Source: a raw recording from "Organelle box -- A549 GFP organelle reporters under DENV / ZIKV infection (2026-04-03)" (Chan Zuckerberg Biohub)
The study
Live A549 human lung adenocarcinoma cells, each well carrying one of six GFP-tagged organelle markers, were imaged in 3D every 6 h on a spinning-disk confocal in dengue-infected, Zika-infected and two uninfected replicate wells.

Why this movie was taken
It is one of 9 fields of the dengue well (C3) with the PNPLA2 marker; Zika (D3) and uninfected (A3, B3) wells were filmed the same way for comparison. Nobody chose this field for what it shows. Left: GFP-tagged PNPLA2, listed as a lipid droplet marker, as a maximum projection that may not span the cells' whole depth. Right: label-free phase reconstructed from brightfield, one plane, so the panels need not show the same depth. Only 4 frames, at 0, 6, 12 and 18 h after the first; filming began a few hours after virus was added (exact delay and dose not given). 0.352 µm per pixel. Fluorescence is reduced in size and shown at fixed contrast with gamma 0.7; the brightest parts can saturate. Bleaching, drift and focus are uncorrected. No channel reports which cells are infected, and cells can move, divide or detach unseen between frames.

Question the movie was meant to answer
Do the amount and distribution of the PNPLA2 signal, and the cells' number and appearance in phase, change over 18 h in a dengue-infected well, or stay the same?

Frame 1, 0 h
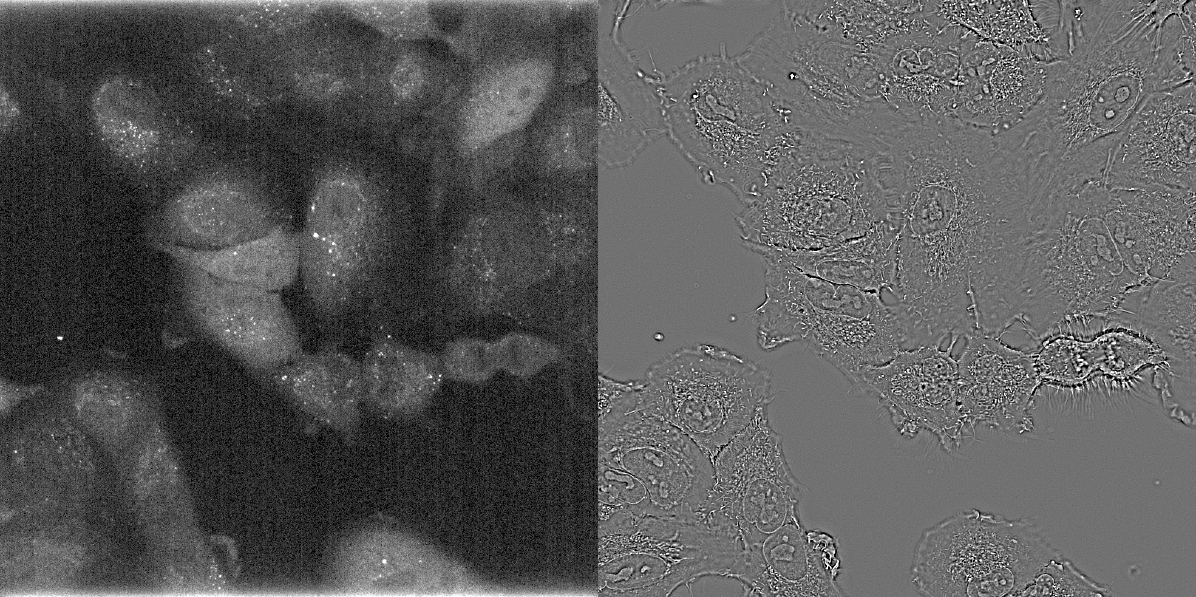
These A549 lung epithelial cells store surplus fatty acids as triglyceride in lipid droplets, and PNPLA2 (ATGL) is the lipase that starts breaking that store down. The enzyme moves between the cytoplasm or ER and droplet surfaces, where CGI-58 activates it and perilipins and G0S2 restrain it, so GFP-PNPLA2 reports where the enzyme is, not how much fat there is or how fast it is hydrolysed. In other work, dengue capsid binds droplets and the virus drives lipophagy, fuelling the β-oxidation that supports replication on remodelled ER. The movie asks whether PNPLA2 shifts accordingly.

A few hours after virus was added, the culture looks healthy: cells lie flat in islands bordering open substrate, with smooth nuclear outlines, clear nucleoli and granular cytoplasm. PNPLA2 is mostly a diffuse haze with scattered puncta, probably droplets, many near the nucleus; one cell has a few larger ones beside its nucleus. Haze and puncta vary independently between neighbours, suggesting uneven expression and lipid load. One compact pair, joined at a waist and fringed with retraction fibres, has probably just divided. Nothing here identifies infected cells, and dengue would probably still be early in its first cycle, so this serves as the starting point.

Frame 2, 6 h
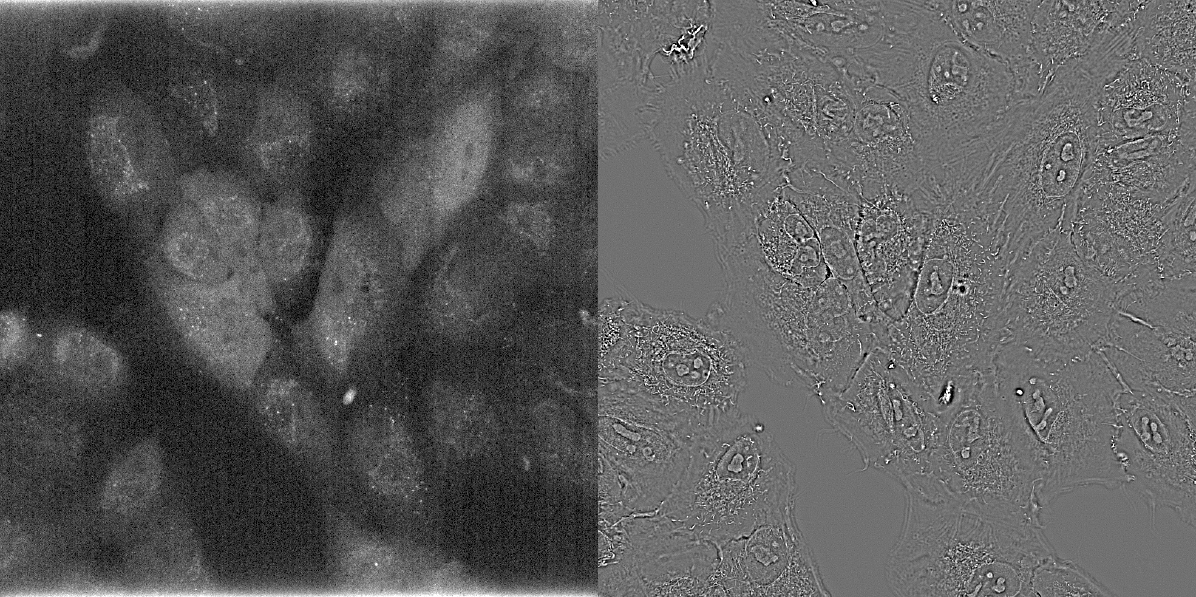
The cells are still growing and spreading rather than succumbing to infection. The compact pair has gone, and two flat cells with clear nucleoli now lie near its former position. They are probably its daughters, re-attached after mitosis, which supports the earlier reading, though 6 h is too long to track them with certainty. Neighbouring cells have extended thin lamellae, cutting the open substrate from about 25% to 14% of the field. One small dense body among them also fluoresces, and could be a cell fragment or debris; no wave of rounding or detachment is visible.

PNPLA2 is less punctate across the field: bright puncta have fallen by about half while most of the diffuse haze persists. The cell in the place of the one with large puncta keeps one bright punctum and a group of small ones toward one end. This could mean smaller droplets, or enzyme released from their surfaces into the cytoplasm or ER. Dengue-driven lipophagy would fit, but so would ordinary lipid use during growth, and slight defocus alone could hide this many puncta. Three uninfected fields lost at most about a fifth of theirs in the same 6 h, so the fall here is steeper, but one field that may be softer in focus cannot assign it to virus.

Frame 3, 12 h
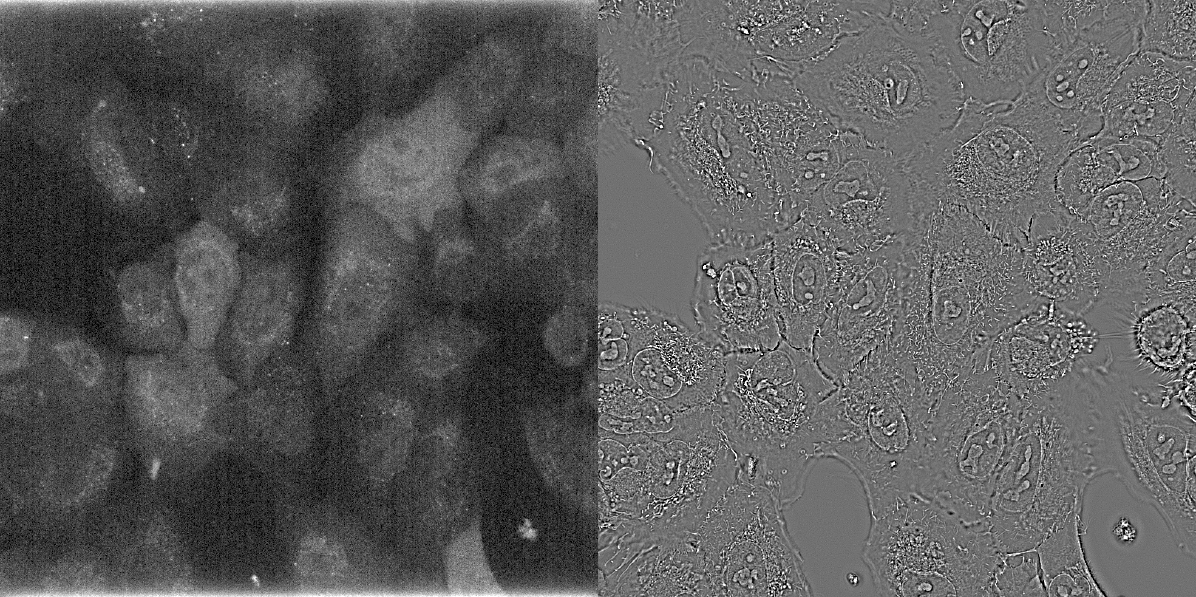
The cells are still migrating and closing ranks, with no sign of collective damage 12 h into filming. The island has advanced over much of the open substrate on one side, while a cell-free gap remains or has opened near the opposite lower corner. Most cells are flat, with intact nuclear outlines and clear nucleoli. A compact cell fringed with retraction fibres has appeared at the field's edge beside another partly cropped dense cell. Division is plausible, but early detachment cannot be excluded. A granular fluorescent body on bare substrate could be the remains of a dead cell or debris.

PNPLA2 remains mostly diffuse, with faint perinuclear rims in some cells that may be ER or crowded cytoplasm. The elongated cell probably matching one that had a cluster of puncta now has only sparse ones, extending the earlier loss locally, although other cells keep theirs. The cluster with the strongest haze has dimmed as its cells separated. Thinner spreading, lower expression or bleaching could explain that, so it does not establish enzyme loss or a dengue effect.

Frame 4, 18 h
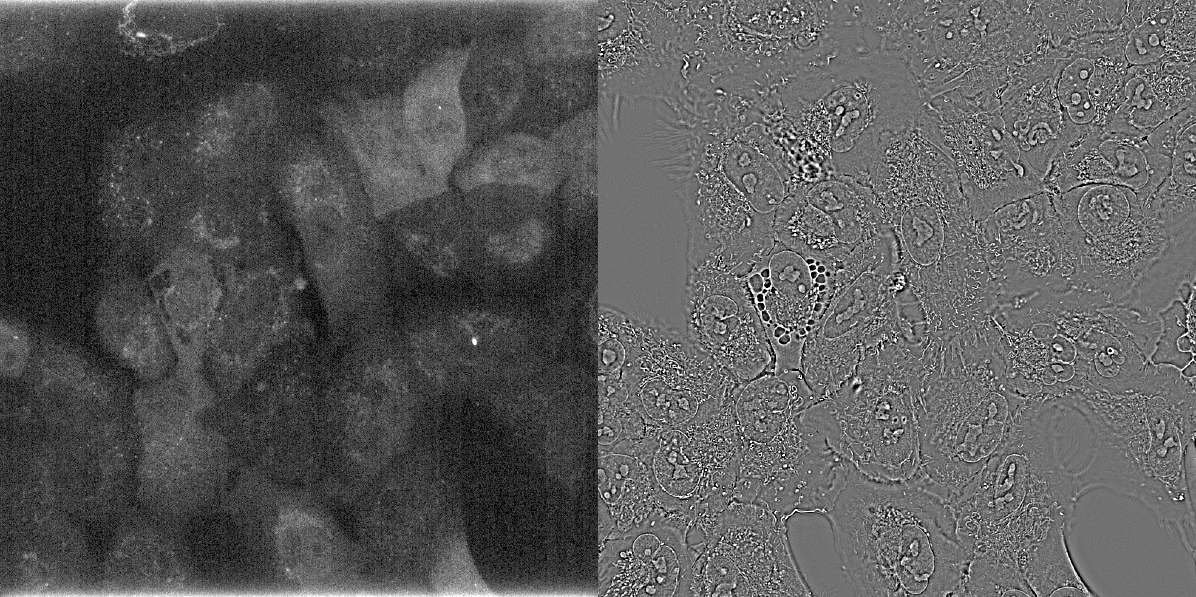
One cell has undergone striking vacuolation, the first clear sign of stress in this field. The teardrop-shaped cell in the central cluster, smooth at 12 h, now has compartments about 2–5 µm across packed around an intact nucleus. They look optically thin in phase, unlike the dense nucleoli, and GFP-PNPLA2 is excluded from the larger ones, leaving dark holes in its haze, so they are probably swollen fluid-filled endosomes, lysosomes or ER rather than enzyme-coated lipid droplets. Nearer the island's edge lies a denser, foamy cluster; PNPLA2 haze and puncta overlap part of it, so it may be something else, such as vesicle-rich cytoplasm or the remains of a dead cell. Flavivirus-driven ER swelling is possible for the vacuolated cell (Zika causes it in other cells [PMC6971992]), but macropinocytosis or unrelated stress would also fit. Three uninfected fields show no such cell at this time, yet infection is unmarked and one cell proves little.

Most cells remain flat with intact nuclei. Part of the island's free margin has pulled back by up to about 15–20 µm, leaving probable retraction fibres, while another gap narrows, so bare substrate stays near 8% and closure has stalled. The compact edge cell is no longer recognizable; its fate is unknown.

PNPLA2 now forms a bright perinuclear mesh with puncta in one partly cropped cell. A granular cell with fainter puncta occupied that site at 12 h, so the enzyme may have gathered there, although the cell could have changed. Elsewhere puncta persist but stay sparse: the field's count has recovered only slightly and is still less than half that at 0 h.

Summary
A549 cells store fatty acids as triglyceride in lipid droplets, and PNPLA2 starts breaking this store down as it moves between cytoplasm or ER and droplet surfaces. GFP-PNPLA2 therefore shows where the enzyme is, not lipolysis or fat content. At 0 h the cells lay in flat islands, with diffuse PNPLA2 and scattered, often perinuclear puncta; a compact pair was probably finishing division. By 6 h the cells had spread, two flat cells lay near the pair's former site, and bright puncta had halved. By 12 h the islands had closed much of the open substrate; PNPLA2 remained mostly diffuse, and the strongest haze had dimmed as its cells separated. At 18 h one centrally placed cell had filled with PNPLA2-excluding vacuoles around an intact nucleus, a foamy cluster had appeared nearby, and one island margin had retracted. One cell at the field's edge carried a bright PNPLA2 mesh. Most cells still looked healthy.

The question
Partly answered. Bright PNPLA2 puncta fall across the field, from roughly 140 at 0 h to 70, 50 and 65 at 6, 12 and 18 h, even though more cells are present. This is not specific to dengue: counts also fell by a third to a half in two of three uninfected fields, but little or not at all in the third, in another dengue field (about 20%) or in a Zika field. Mean haze over the cells drops about 16%, within the range of those uninfected fields (a 26% fall to no change), and bleaching, thinning and focus affect both measures. In phase, recognizable nuclei rise from about 26 to 34 and bare substrate shrinks from about 25% to 8% by 12 h, then stays there, without visible mass death; the uninfected fields also fill. Conspicuous vacuolation appears only at 18 h, clearly in one cell. Vesicle-packed bodies also appear at 12–18 h in the other dengue field and the Zika field, and none was seen in the three uninfected fields, which is suggestive but far too few fields, without an infection marker, to assign a dengue effect. The 18 h may also be too short for overt damage.

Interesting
1. The vacuoles, about 2–5 µm across, exclude PNPLA2 and leave the nucleus intact. They could be swollen endolysosomes, macropinosomes or ER. I am confident of the vacuolation, but not of its origin or any viral cause. Dextran uptake, LAMP1 and ER markers with dengue NS3 or E staining, across many infected and uninfected fields, would separate these.

2. In the brightest cells, haze also covers the nucleus, with dark spots that coincide with nucleoli in phase (0–12 h) and are about 15–20% dimmer than their surroundings. Some GFP, perhaps cleaved from PNPLA2, is probably nuclear, although cytoplasm above or below could contribute in projection. Confidence is moderate. Single z-slices and an anti-GFP blot would test it.

3. PNPLA2 forms a perinuclear mesh in one cell at 18 h, where a granular cell with fainter puncta lay at 12 h. This could be ER-associated enzyme, clustered droplets or overexpression; a single cropped cell, not tracked between frames, gives low confidence. Lipid dye and ER co-imaging at minute intervals, with NS3 staining afterwards, would show whether enzyme moves there and whether infection matters.

